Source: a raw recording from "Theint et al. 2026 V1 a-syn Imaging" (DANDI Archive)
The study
Lewy body dementias involve alpha-synuclein aggregates in cortical neurons and impaired visual perception. The authors inject primary visual cortex (V1) of Thy1-jRGECO1a mice with alpha-synuclein pre-formed fibrils, which seed aggregates, or a control solution, and image the awake mice through a cranial window over the following months.

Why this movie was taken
It is one of many recordings collected to measure spontaneous and visually evoked activity. Here the awake, head-fixed mouse faces a black screen, 4 months after injection; the file does not say which injection it received. The plane is in upper-layer V1, 56 µm deep. Left: fluorescence of the red calcium indicator jRGECO1a, which brightens in neurons and their processes when they fire; it does not report aggregates. Right: rise above baseline (dF/F, 0 to +83%) in the same field, against each pixel's 30th percentile in the clip; the faint flickering grain is photon noise. The clip is a 59.6 s excerpt (600 of 3000 raw frames, 10 Hz), four raw frames averaged per frame, so about 0.4 s each and brief events are blurred. Pixels are 1.1 µm. Frames are rigidly aligned, but motion in depth remains. It was not chosen for its content and may be uneventful.

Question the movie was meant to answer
Without a patterned visual stimulus, which neurons and processes in this field change in calcium signal, when, how often, and are the changes isolated or shared?

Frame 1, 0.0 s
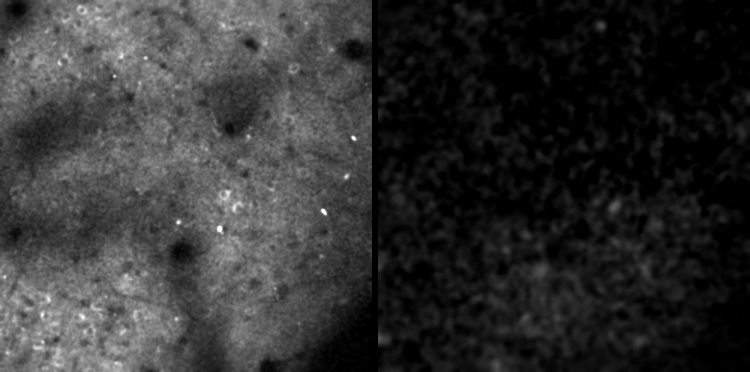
Excitatory neurons in superficial V1 are at or near rest, with at most weak, patchy calcium elevation. At 56 µm the plane probably grazes layer 1 and the top of layer 2. Most of the fluorescence comes from neuropil, the felt of dendrites and axons, where layer 2/3 and layer 5 apical tufts meet long-range inputs. Scattered rings are probably cell bodies with indicator excluded from the nucleus; they crowd in one corner, where the plane may cut deeper into layer 2. Round dark gaps are vessel cross-sections or unlabelled cells, and the broad dark bands are probably shadows of vessels above. The compact brightest spots may be indicator accumulations or lipofuscin, so brightness alone does not mean firing.

Spikes open voltage-gated calcium channels, calcium binds jRGECO1a, and fluorescence rises quickly and decays over hundreds of milliseconds. With no patterned stimulus, activity comes from recurrent circuitry and from inputs tied to arousal and movement. The recording tests whether such events are private or shared.

Now dF/F is low. One soma-sized spot in the central ring cluster stands modestly above its surroundings, perhaps a small or decaying transient. A faint haze over the adjacent neuropil could be weak population activity or a slight depth shift.

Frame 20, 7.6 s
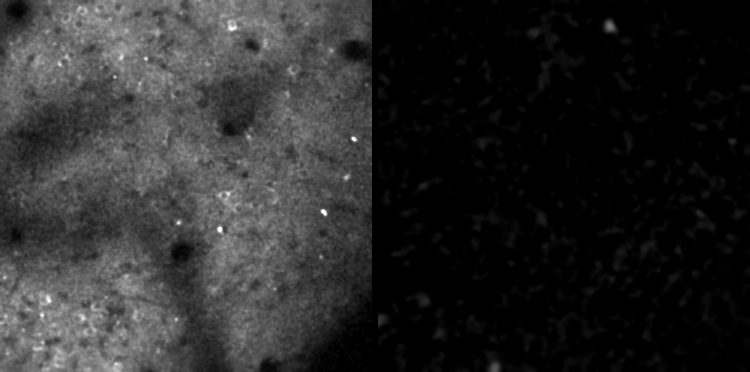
Individual neurons are firing in brief, mostly separate bursts, with two moments of wider co-activity. Near 2.4 s a ring-shaped soma at the upper edge brightens with a few scattered cells. At 2.8 s a triangular body with a thin upward extension, at the edge of the crowded layer 2 corner, flares together with a ring in the central cluster; it loses about two thirds of its rise by 3.2 s, as expected when calcium is cleared after a short burst. At 4.4 s neuropil calcium climbs to about twice its opening level while several corner cells and upper-left somata brighten, then returns to baseline by 5.2 s, so input to dendrites and axons is probably shared at that moment.

Other firing needs no such surge. Near 6.4 s a single spot lights up within a vessel shadow and is gone by 7.6 s. The upper-edge soma fires again at 5.6 and 7.6 s, joined then by a cell at the lower edge. Its ring stays in place and brightens while nearby landmarks hold steady, which favours repeated spike bursts over depth motion. Recurrent input probably brings different small groups to threshold.

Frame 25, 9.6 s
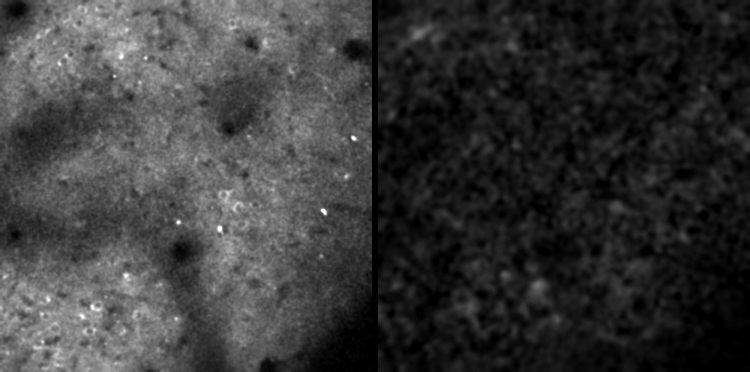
Activity passes from the earlier cells to others over about two seconds, while calcium rises in the surrounding neuropil. The upper-edge soma, still fully raised at 8.0 s, has lost more than half of its signal by 8.4 s, as expected when spiking stops and calcium is pumped out. At 8.4 s one ring-shaped cell in the central cluster brightens together with scattered cells elsewhere, then drops by 8.8 s. At 9.2 s an elongated patch beside it is raised, perhaps neighbouring cells or local processes, so the cluster's members need not fire together.

A cell at the edge of the crowded layer 2 corner stays modestly raised from 8.8 to 9.6 s, suggesting repeated spikes; another soma-sized spot near the vessel shadow joins it at 9.6 s.

The field-wide neuropil rise grows from about 3% at 8.0 s to 9% at 9.6 s, roughly twice the opening haze and similar in every part of the field. Shared input to dendrites and axons probably recurs alongside private firing.

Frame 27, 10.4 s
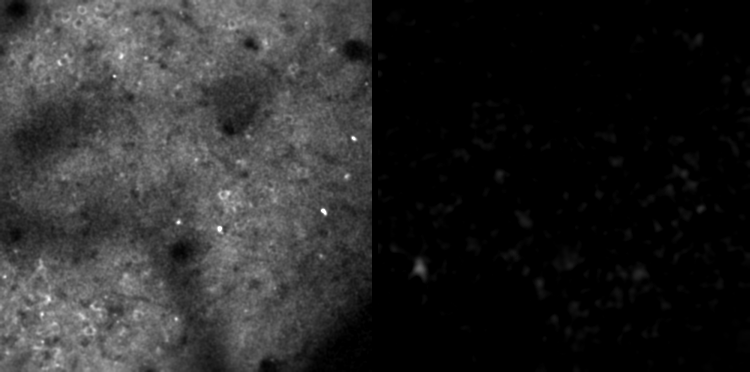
Shared calcium collapses across superficial V1 within two frames, as input to dendrites and axons probably falls away together. The 9.6 s haze, including the soma-sized spot near the vessel shadow, largely fades by 10.0 s, and by 10.4 s the neuropil lies below its usual baseline everywhere. In V1 neurons of Thy1-jRGECO1a mice the indicator's half-decay after a response is only 110 to 180 ms (PMC6181368), so calcium clearance can account for this speed.

The tissue itself stays in the same plane. Upper-left rings, vessels and the compact bright spots keep their shapes and places across the drop; the rings merely stand out more as the felt around them dims. The crescent-shaped cell in the central cluster and bright cells in the layer 2 corner lose signal with it.

The one strong rise is the triangular body at the edge of the corner, with its thin upward extension, perhaps a pyramidal soma and dendrite. It fired at 2.8 s too, so a second burst, isolated against silent neuropil, is likely.

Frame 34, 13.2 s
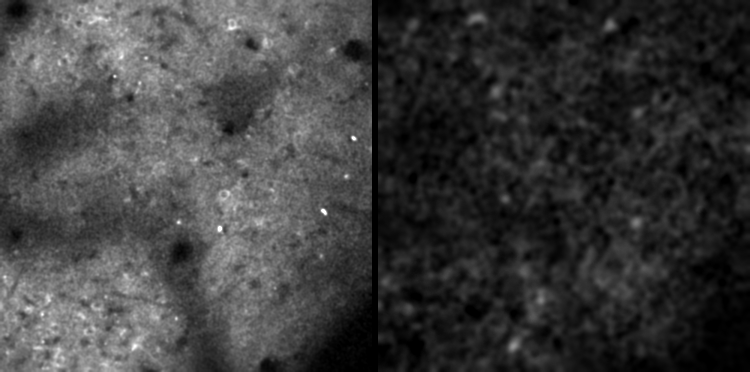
Shared calcium returns to the neuropil after about two seconds of near silence. The dendrites and axons are at their lowest around 11.2 s, recover to baseline by about 12.0 s, and then rise steeply to roughly 11% above it at 13.2 s in every part of the field. Vessels, the upper-left rings and the compact bright spots hold their shapes through the rise, so growing common input is likelier than tissue movement.

Scattered neurons fire with it. At 13.2 s the upper-edge soma brightens at its usual place, and an elongated upper-left patch and corner cells are raised. The central ring stands out alone because its neighbours are quiet.

Within the quiet stretch, one ring-shaped soma right of the cluster brightens at 10.8 s and fades by 12.0 s, a plausible private transient. A spot beside the central vessel lights only at 12.8 s. The triangular body has lost more than half of its rise by 10.8 s and all of it by 11.2 s while the rings around it stay put, as expected of a brief burst.

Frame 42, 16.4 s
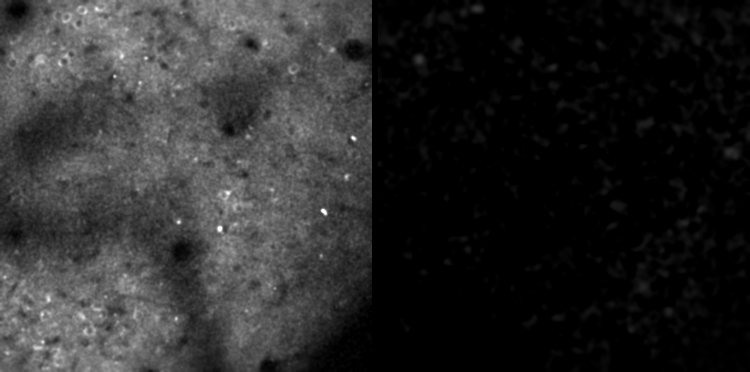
Around 13.6 s, layer 2 neurons fire within a shared rise in neuropil calcium, the strongest so far at about 14%. Several cells in the crowded corner, one beside the central vessel and another beside the small upper vessel light up together. The haze eases by 14.8 s, then swells again near 15.6 s without returning to baseline between. Inactive rings and vessels stay the same throughout, which supports common input to dendrites and axons.

The cells then diverge. A different corner cell dominates at 14.4 s and fades by 14.8 s, a spot at the upper-left shadow's edge stays raised from 14.4 to 15.2 s, and the cell beside the central vessel, quiet in between, relights at 15.2 s, suggesting a second burst.

An upper-left soma flares at 16.0 s and nearly fades by 16.4 s, plausibly one short burst. The field-wide drop at 16.4 s, from 7% to just below baseline, is again best read as shared input ending and calcium being cleared: the upper-left rings keep their places, and the faint ring at upper right was already outlined during the earlier quiet stretch.

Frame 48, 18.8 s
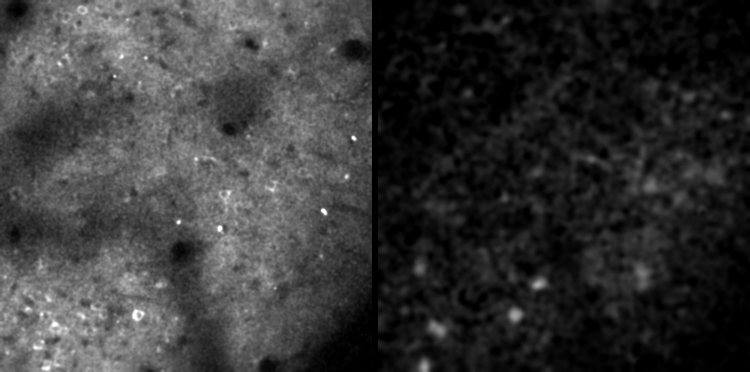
Neuropil calcium climbs again, starting locally. Right of the central vessel, toward the lower edge, a diffuse patch of processes emerges around 17.2 to 17.6 s while the rest of the field is still at or below baseline, and spreads through 18.0 s. A compact, branched focus flares within it at 18.4 s and softens by 18.8 s, perhaps a dendritic branch point or small soma. This order favours locally shared input to dendrites and axons that later widens; outlines hold throughout.

Cells keep their own timing. One at the margin of the crowded layer 2 corner flashes at 16.8 s; another near the right edge is active from 17.6 to 18.0 s; a soma at the lower edge, below the corner, stays raised from 17.6 s onward, suggesting repeated spikes. A corner ring already faintly visible at 18.4 s brightens in place at 18.8 s, probably firing. A thin curved process brightens then too, perhaps a dendrite or axon filling with calcium as the shared rise reaches about 7%.

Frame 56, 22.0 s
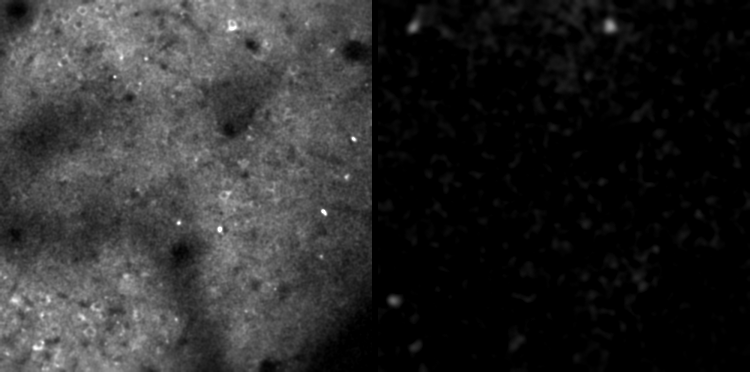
Local groups of layer 2 neurons fire within another shared rise, which then ends abruptly. The 18.8 s haze dips at 19.2 s and returns more strongly, to about 11% at 20.0 s, as one corner ring gives way to other cells. Adjacent spots beside the central vessel rise together and fade by 20.8 s, suggesting shared drive. The lower-edge soma below the corner, already active, surges at 19.6 s to the strongest signal of the interval and fades over the next second, probably a burst within a longer train.

The ring-shaped soma right of the central cluster gives clearer evidence of private timing: outlined at 18.8 s, it brightens in place to 20.8 s and is weak by 21.6 s. A cell at the upper vessel shadow's edge remains raised from 20.8 to 21.6 s.

At 22.0 s neuropil calcium drops below baseline everywhere while rings and vessels stay as they were, as at 10.4 s. The upper-edge soma nevertheless brightens sharply, in the same place as at 7.6 s, so it is probably firing independently of the shared input.

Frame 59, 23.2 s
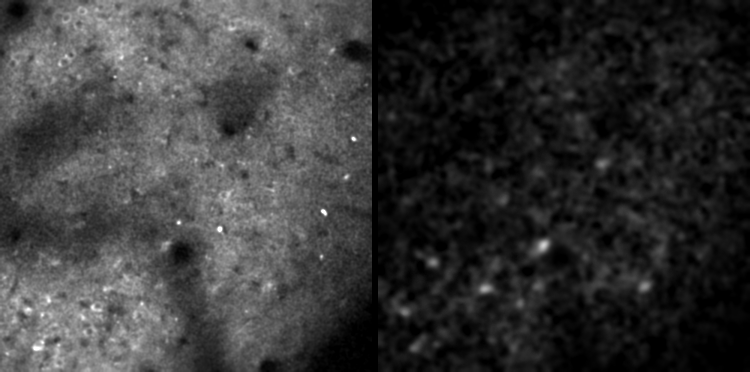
Layer 2 neurons change over within about a second as neuropil calcium climbs from its low point to about 8%. The upper-edge soma stays bright through 22.4 s, while two cells in the crowded corner strengthen. By 22.8 s the upper-edge soma has lost nearly all its rise with its surroundings unchanged, so a spike burst has probably ended and calcium is being cleared.

A spot beside the central vessel emerges at 22.8 s and is stronger at 23.2 s, when a cell at the corner's margin and another to the right of the vessel join it. A neighbouring spot present at 22.8 s is already gone. This suggests staggered firing within a shared rise. The vessel-side spot lies apart from the vessel-side cells active at 13.6 and 20.0 s, so several neurons near this vessel fire at different times rather than one bursting repeatedly. It borders a darkened patch at the vessel, where little signal is expected because the lumen is unlabelled.

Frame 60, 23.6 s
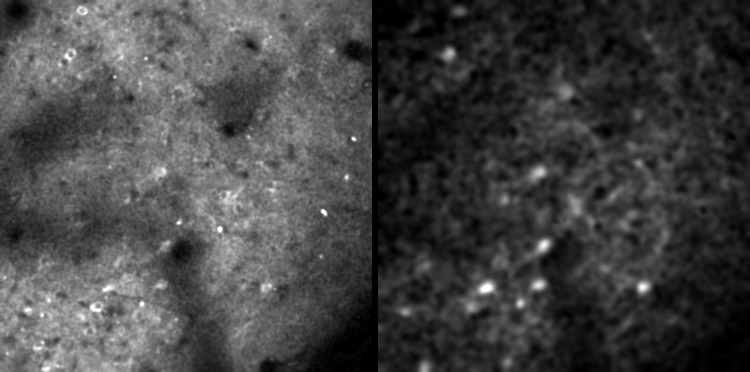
Several layer 2 neurons fire together as calcium rises across the surrounding dendrites and axons to about 16%, the largest shared rise yet. The corner-margin cell and the one right of the central vessel, already raised at 23.2 s, brighten in place. A faint spot just below the vessel and a smaller one beside it strengthen too, while a soma above and left of the vessel becomes clear. Growth of signals already under way favours accumulating calcium from repeated spikes, perhaps driven by shared input, though not everyone joins: a cell above the central cluster fades.

The vessel-side spot now has a thin process running away from the vessel, probably a dendrite filling with calcium.

The neuropil rise is steepest around the central vessel and central cluster, about 20% against 9% in the upper-left region, so the shared input is uneven. An upper-left ring brightens at its usual place, so it probably fires too.

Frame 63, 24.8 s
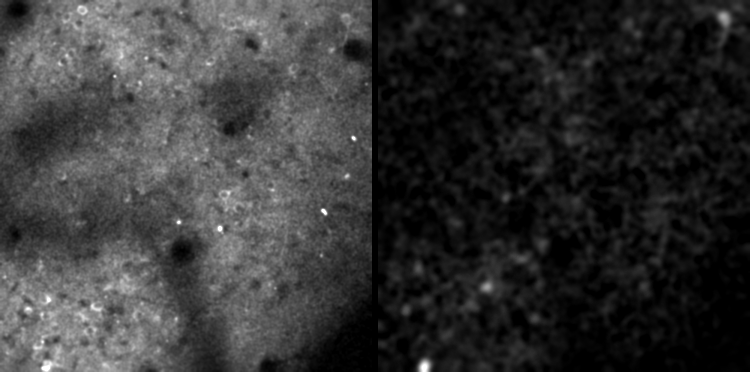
The shared episode winds down as layer 2 neurons stop bursting and clear calcium. Neuropil and the cell above the vessel weaken first, by 24.0 s, while the corner-margin cell and the one right of the vessel stay bright and the cell just below the vessel strengthens. Most of these fade by 24.4 s, and by 24.8 s only the corner-margin cell remains clear. This staggered decline fits bursts ending at different times.

The triangular body, with short processes, flares again at 24.0 s and loses nearly half its rise by 24.4 s. The lower-edge soma below the corner, last active near 19.6 s, instead brightens by 24.0 s and stays high as the field darkens, suggesting continued private firing.

By 24.8 s a cell with a thin descending process appears in the upper-right corner. Rings, vessels and bright spots elsewhere are unchanged, so it is more likely a soma and dendrite filling with calcium than tissue entering the plane. A separate spot lights on the vessel-side process's path at 24.0 s, where another cell fired at 20.0 s, so that thin line may partly be a neighbouring cell.

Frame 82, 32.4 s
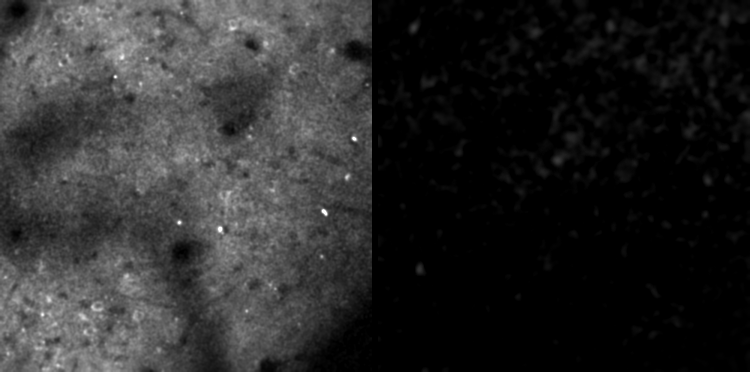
Superficial V1 settles into its quietest stretch so far, while single neurons keep firing against it. Neuropil calcium wanes from about 26 s and reaches its lowest level at 29.2 s, roughly 8% below its usual baseline across the field, which fits waning shared input to dendrites and axons.

Cells fire alone or in small groups. At 25.2 s an elongated body with tapering processes in the layer 2 corner flares for a single frame. The corner-margin cell fires again at 26.8 s and fades at 27.2 s. At 28.0 to 28.4 s a round spot and a crescent beside it brighten, with thin lines running toward the central vessel at 28.0 s, probably dendrites. The upper-edge soma joins at 28.8 s.

The triangular body fires at 29.6 to 30.0 s, when neuropil is almost at its minimum, so local firing does not need the shared rise. It is absent at 31.2 s and fires again at 32.0 s, as another neuron above the central vessel lights together with a thin horizontal process, probably its dendrite, which fades by 32.4 s. Weak neuropil signal returns mainly in the upper half, suggesting regional input.

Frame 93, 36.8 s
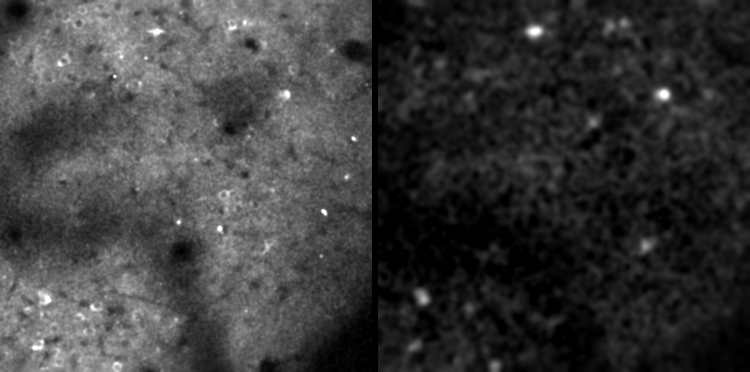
Activity in superficial V1 concentrates in the crowded layer 2 corner, then scatters as the quiet stretch ends. One ring-shaped soma flares at 32.8 s, stays high to 33.6 s, dips at 34.0 s and recovers fully by 34.8 s before fading by 35.6 s, while neuropil calcium is mostly near baseline. Its ring is present before and after, so repeated spike bursts explain it better than movement into the plane.

The triangular body brightens with a thin descending process at 32.8 to 33.2 s and has nearly faded by 33.6 s. The stable surroundings favour brief firing with calcium in a dendrite. Some corner neighbours light with these cells, but only briefly, suggesting shared drive with private durations.

By 36.0 s a lower-edge soma nearer the central vessel and another corner cell take over; the latter strengthens in place. At 36.8 s neuropil rises to about 10% as two new upper somata flare, one elongated and lying apart from the earlier upper-edge soma, the other beside the upper vessel shadow. A branched focus appears near, but not at, the site of the one at 18.4 s. Inactive outlines hold, so these are probably cells joining a shared rise.

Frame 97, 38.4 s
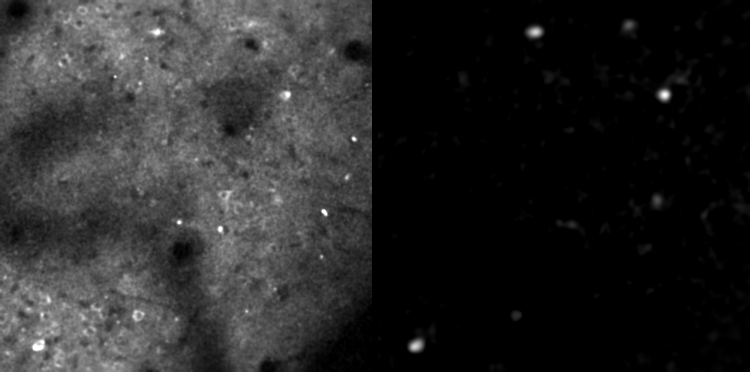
A few layer 2 neurons keep firing while the shared neuropil rise collapses, so their calcium separates from the background. Neuropil signal falls from about 10% at 36.8 s to 5% below baseline by 38.4 s, yet the elongated upper soma that lit at 36.8 s remains bright throughout; it is not the upper-edge soma seen earlier, which fires only briefly around 37.2 s. One cell low in the crowded corner, weak at 36.8 s, brightens in place by 37.2 s and stays high, suggesting repeated spikes rather than one brief burst.

Other cells differ. The soma beside the upper vessel shadow drops by 37.2 s and flares again at 38.0 to 38.4 s against falling neuropil, consistent with two bursts. The branched focus peaks at 37.2 s and then fades. A spot next to the central vessel strengthens until 37.6 s but is gone by 38.0 s.

A different corner ring brightens at 37.6 to 38.0 s at the place where a cell fired at 18.8 s. Its outline persists as its signal falls by 38.4 s, as expected of a burst followed by calcium clearance.

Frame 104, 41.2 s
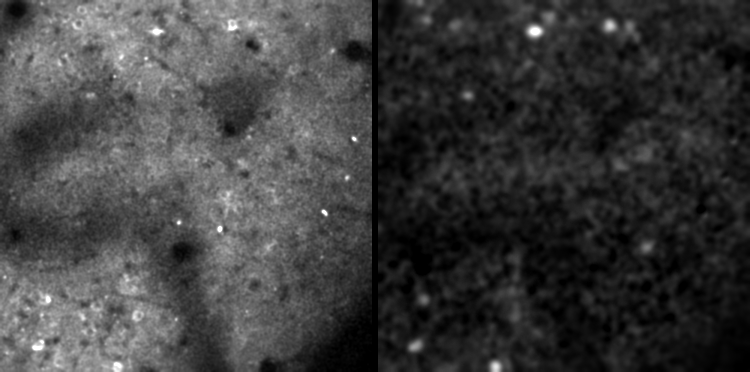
Layer 2 neurons in the crowded corner fire in alternating bursts while neuropil calcium is moderate. At 38.8 s neuropil jumps back, strongest in the upper right, as several cells switch: the previously dominant low corner cell dims, another corner cell and the lower-edge soma nearer the central vessel flare, and an upper-left ring brightens in place. A very slight tissue movement cannot be excluded at this step, but the main rings keep their positions. That corner cell then weakens by 39.2 s, flares at 40.0 to 40.4 s, and fades again by 40.8 s as its dimmed neighbour recovers, which favours real, alternating bursts.

The soma beside the upper vessel shadow declines through 39.2 s and is gone by 40.0 s, consistent with calcium clearance. At 40.0 s a crescent with thin processes below the elongated upper soma lights briefly, perhaps a dendritic branch or the cap of a soma.

By 41.2 s the elongated upper soma and the lower-edge soma brighten again, joined by the original upper-edge soma. Their recovery alongside a neuropil rise to about 11% suggests renewed, partly shared firing.

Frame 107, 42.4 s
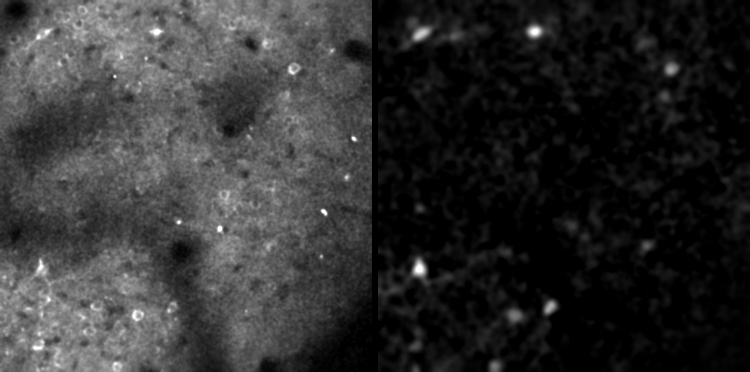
The shared neuropil rise collapses again while several neurons begin or sustain bursts of their own. The haze holds at about 11% to 41.6 s, weakens by 42.0 s and is nearly gone by 42.4 s. Rings and vessels keep their places, so falling input to dendrites and axons is likelier than a change of plane.

The elongated upper soma, active since 36.8 s, stays bright throughout this turnover, which favours sustained spiking. The lower-edge soma peaks at 41.6 s and loses more than half of its rise over the next 0.8 s with its ring still visible, consistent with a burst ending and calcium being cleared.

The triangular body fires from 42.0 s and strengthens by 42.4 s with thin processes, probably dendrites. An elongated upper-left body with tapering ends lights at 42.0 s and persists; neighbouring rings are unchanged, so it too is probably a neuron starting to fire. A ring right of the upper vessel shadow, faintly outlined in earlier quiet stretches, brightens in place. As neuropil falls, activity therefore shifts from shared to private.

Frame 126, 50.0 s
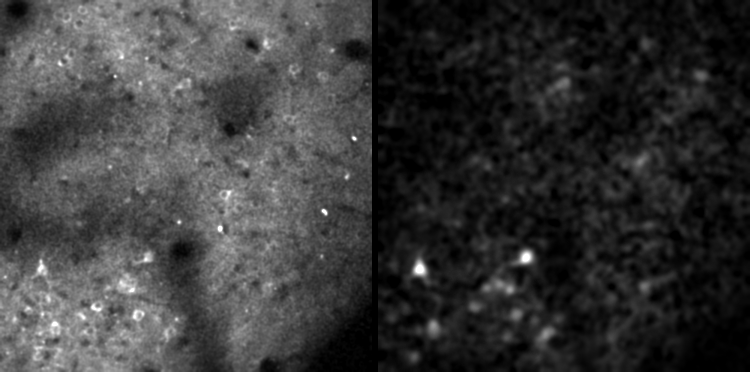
Layer 2 neurons fire in brief, mostly separate bursts, then the crowded corner becomes active as a group. The elongated upper soma's long burst ends by 43.6 s, after about seven seconds. A soma low in the corner flares strongly then and is mostly quiet by 44.4 s, its ring still visible, as expected when spiking stops and calcium is cleared. The triangular body stays bright from 42.4 to 46.0 s and has faded by 46.8 s, outlasting any single transient, so it probably spikes repeatedly.

Neuropil calcium recovers from about 44.8 s, first on the right, reaching about 9% at 45.6 s. A compact spot just above the central vessel lights from 45.2 to 46.8 s, and the elongated upper soma fires again at 46.8 s. At 48.8 s a corner ring already raised at 47.6 s surges as the two somata flanking the small upper vessel, one of them the original upper-edge soma, flare; the other peaks at 49.2 s. All three have dropped by 50.0 s.

The triangular body then fires again from 49.6 s with several corner cells, one bearing a thin process, probably a dendrite, toward a patchy cluster. Shared local drive is plausible; surrounding outlines are unchanged.

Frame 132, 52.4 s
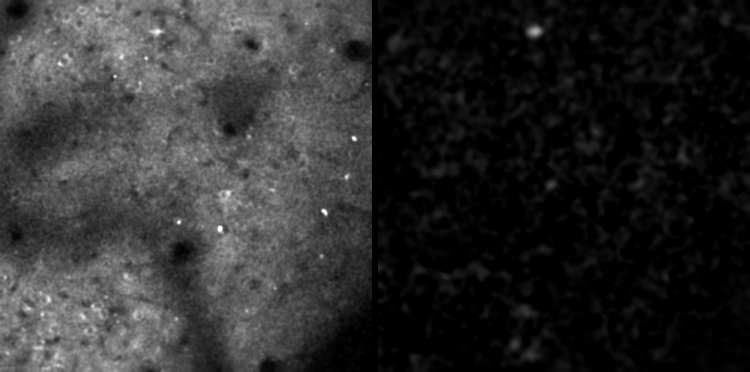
The crowded corner's group event breaks up, and layer 2 neurons fire in staggered bursts before superficial V1 falls quiet. The cell near the central vessel and its patchy neighbours fade from 50.0 to 50.8 s, while one corner ring flares again at 50.4 s, its second burst since 48.8 s. Neuropil calcium instead peaks around 50.8 s, at about 14%, as the corner somata wane, so the haze is probably driven partly by other axons and dendrites rather than these cells alone.

The triangular body loses about two thirds of its signal by 50.8 s, then surges at 51.2 to 51.6 s with a thin descending process, while neighbouring corner rings hold. This favours two separate bursts. A soma right of the upper vessel shadow has its own burst at 50.8 to 51.2 s.

The haze collapses from 51.6 s and is nearly gone by 52.4 s. The elongated upper soma, which fired at 36.8 to 43.6 s and again at 46.8 s, lights once more against the quiet background, so its bursts recur independently of the shared input.

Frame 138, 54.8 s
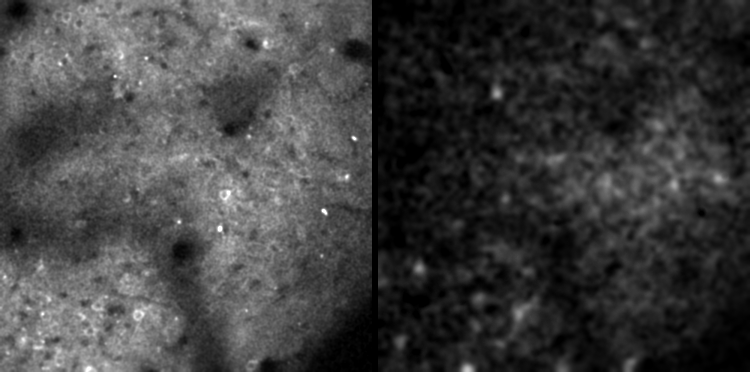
Superficial V1 leaves its quiet spell with a brief near-synchronous burst among scattered layer 2 neurons, followed by a regional rise in neuropil calcium. Shared signal is lowest at 52.8 to 53.2 s, when only the elongated upper soma is clearly active; its burst has largely ended by 53.6 s.

At 53.6 s the central ring brightens in place. The triangular body, a soma just above the small upper vessel and a right-side spot, all raised at 53.6 s, peak at 54.0 s with a corner cell. They have weakened or gone by 54.4 s, consistent with shared firing followed by calcium clearance. Thin processes from the triangular body, probably dendrites, brighten with it.

Neuropil dips slightly at 54.0 s, then climbs through 54.8 s, reaching about 21% right of the central ring but only 5% in the upper-left region. Its rise as the somata fade suggests activity in other axons and dendrites, and its patchiness points to local input. A corner ring that fired at 18.8 and 37.6 s brightens in place from 54.4 s, probably a further burst.

